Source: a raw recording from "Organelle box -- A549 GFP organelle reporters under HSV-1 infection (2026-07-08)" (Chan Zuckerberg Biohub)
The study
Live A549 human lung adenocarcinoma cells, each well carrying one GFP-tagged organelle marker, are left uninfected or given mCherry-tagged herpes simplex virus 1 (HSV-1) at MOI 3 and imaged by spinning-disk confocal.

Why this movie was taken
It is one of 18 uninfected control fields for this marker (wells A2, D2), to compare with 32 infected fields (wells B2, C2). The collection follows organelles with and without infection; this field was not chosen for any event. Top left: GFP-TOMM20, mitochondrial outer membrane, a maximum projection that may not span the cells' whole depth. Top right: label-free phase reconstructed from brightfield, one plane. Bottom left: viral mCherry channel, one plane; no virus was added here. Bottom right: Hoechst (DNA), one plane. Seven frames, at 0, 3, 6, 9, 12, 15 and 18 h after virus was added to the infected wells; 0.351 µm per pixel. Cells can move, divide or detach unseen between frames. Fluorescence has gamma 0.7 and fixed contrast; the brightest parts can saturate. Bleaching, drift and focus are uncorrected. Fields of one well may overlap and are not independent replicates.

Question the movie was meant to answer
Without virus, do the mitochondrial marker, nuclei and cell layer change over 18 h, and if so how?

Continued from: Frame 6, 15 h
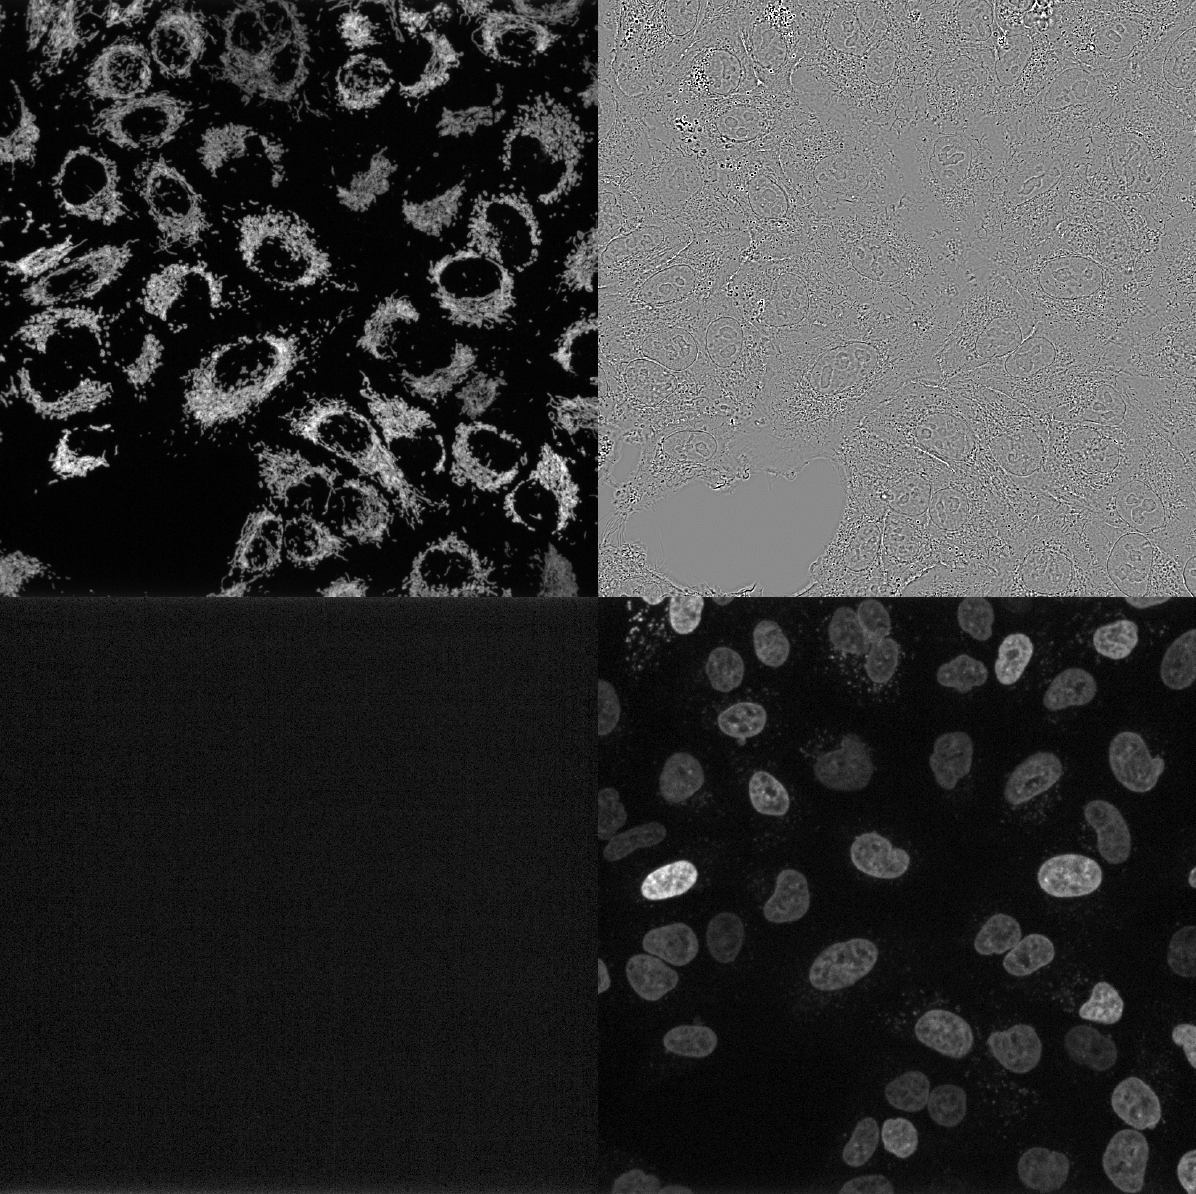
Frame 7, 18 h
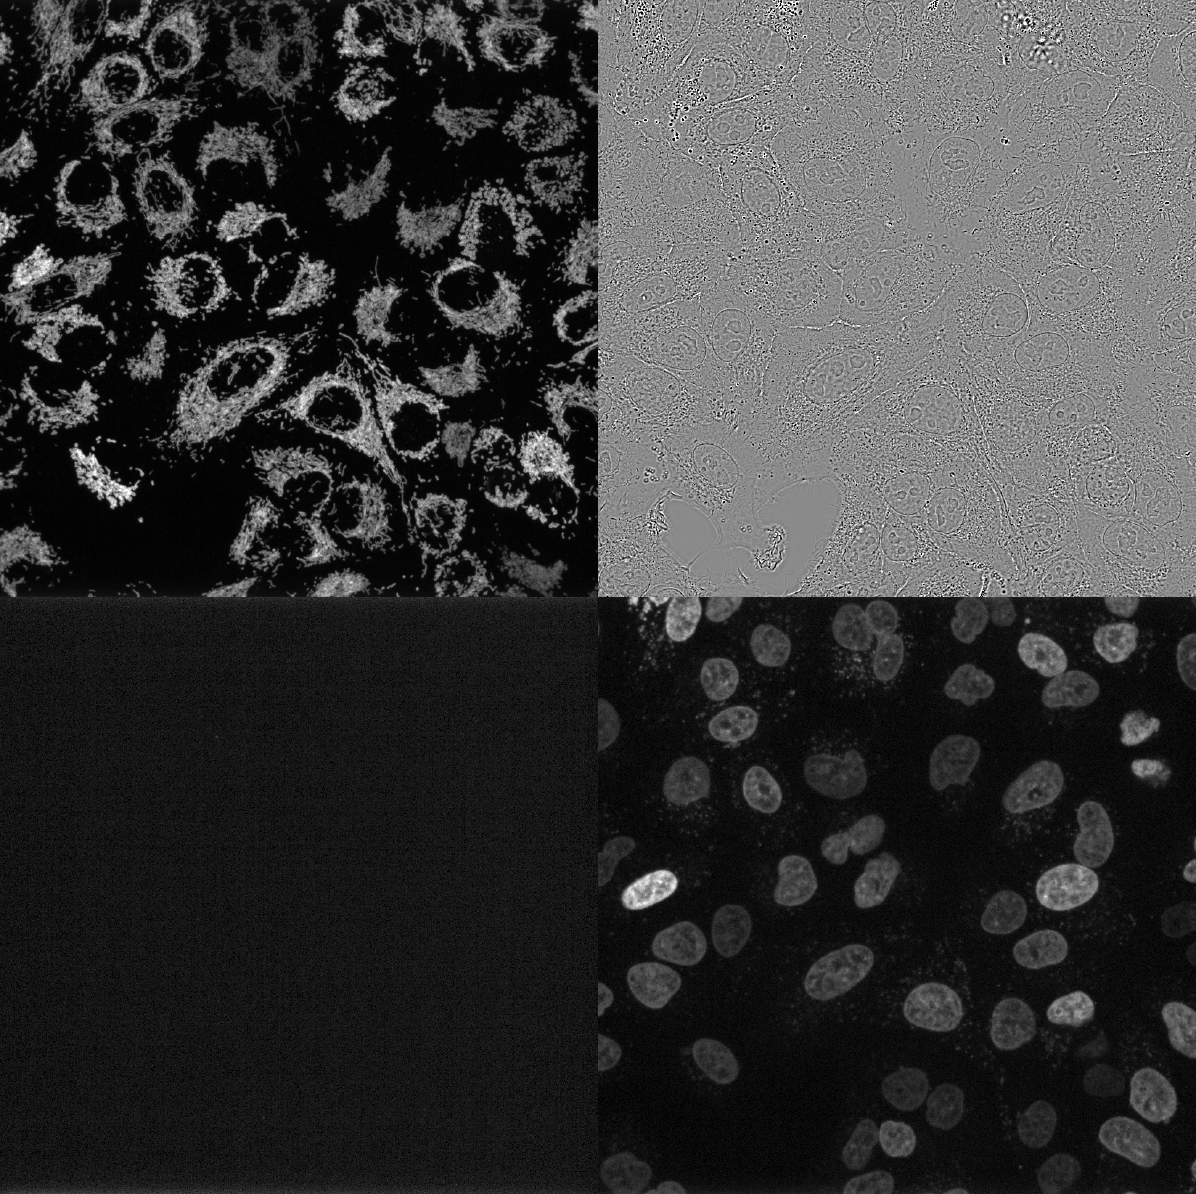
The layer is still dividing as it approaches confluence, with four probable divisions since 15 h. Even the lobed cell of the former central pair has now probably divided: its single nucleus and mitochondrial ring are replaced by two networks, one beside an oval nucleus, the other beside a nucleus pinched into two unequal lobes. The two lobes together hold about as much Hoechst signal as the sister, and the parent's nucleus was itself lobed. Inherited nuclear shape is therefore likelier than gross chromosome loss, though a single plane cannot exclude missegregation.

In the upper right, a large nucleus has given way to two small, bright, irregular ones on either side of a new straight cell boundary, each among dispersed short mitochondria, which fits late telophase or early G1. At the lower right, the dim nucleus whose mitochondria had closed into a ring is replaced by two small dim nuclei in adjoining cells with separate networks. A cell at the lower margin has probably divided too.

A Hoechst-negative bridge of cell membrane, probably lamellipodial, now splits the remaining space into two small openings, together about 2% of the field; a granular body on its edge may be a ruffle or fragment.

Granular networks persist in some cells while neighbours send out long tubules, so mitochondrial shape varies by cell rather than fragmenting across the layer. With mCherry at background throughout, 18 h without virus brought proliferation, gap closure and reversible mitochondrial repositioning, without widespread cell loss.

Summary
These A549 cells behaved as a healthy, cycling epithelial line filling open space. At 0 h they formed an incomplete layer with an isolated cluster and one prometaphase-like cell. By 3 h that cell had given way to two daughters, and probable divisions continued in every interval, with at least four in the last; paired compact chromatin at 12 h became flattened interphase nuclei by 15 h. Division, with some immigration, roughly doubled the nuclei in view, from about 30 to 55-60. Cells also spread and migrated: the cluster flattened and met the main layer by 9 h, joined it by 12 h, and the central gap had closed by 15 h. Open area fell from about 32% of the field at 0 h to 13% at 9 h and 2% at 18 h, when only two small openings remained.

TOMM20 showed each cell reshaping its mitochondria individually. Daughters each inherited mitochondria and generally had interphase networks by the next frame. Non-dividing cells switched between one-sided crescents and perinuclear rings, probably as microtubules, centrosome position and cell spreading changed. Mitochondrial area rose about 1.8-fold, in step with nuclear number, so mitochondria kept pace with growth. Networks ranged from granular to long tubules, without layer-wide collapse.

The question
Yes, without virus this layer changed, mainly through growth. Nuclei multiplied, cells closed nearly all the open space, and mitochondria were repositioned and partitioned. The share of mitochondrial area in short pieces stayed near 4%, so there was no trend toward fragmentation. TOMM20 brightness within mitochondria fell by about 17%, and median nuclear Hoechst by about half. Bleaching, dye loss or focus could explain these falls. Dilution by division cannot account for all the Hoechst loss, because a nucleus that never divided lost more than half its signal between 3 and 18 h. Three other uninfected fields, two from another well, showed the same directions of change. Viral mCherry stayed at background, and no widespread death appeared.

The movie answers the descriptive question clearly for this field, but only partly for the control condition. It is sampled every 3 h, nuclei and DNA are seen in one plane, and fields of one well are not independent. Changes within single mitochondria, true TOMM20 amount, and effects of HSV-1 cannot be judged from it.

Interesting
1. A weakly TOMM20-positive cell at the upper edge seems to hold several dim, touching nuclei inside one mitochondrial network: two are visible at 0 h and three from 9 to 18 h, as more of it enters the field. It may be multinucleate after failed cytokinesis, or several overlapping cells. Confidence is low to moderate. A membrane label with z-stacks, and faster imaging of H2B through mitosis, would decide. The lobed nucleus at 18 h deserves the same test, although its lobes together nearly match its sister's Hoechst signal.

2. Extranuclear Hoechst puncta increase about sixfold, from roughly 50 to 300 per field, while nuclei only double. The three other uninfected fields also end near 300, so this is a feature of the control condition. The puncta could be dye trapped in lysosomes, ingested DNA, mitochondrial nucleoids or mycoplasma. The increase is clear, but their identity is unknown. LysoTracker, anti-DNA staining with TOMM20, and mycoplasma PCR would separate these.

3. The giant cell's phase-visible vesicles grew from about 4 µm at 3 h to about 7 µm at 6 h, yet at 9 h there were two smaller nuclei of similar Hoechst content and no large vesicles. The vacuoles may be reversible macropinosomes cleared around mitosis. Confidence is moderate for the sequence, low for the mechanism. Fluorescent dextran uptake with 5-minute imaging would test it.

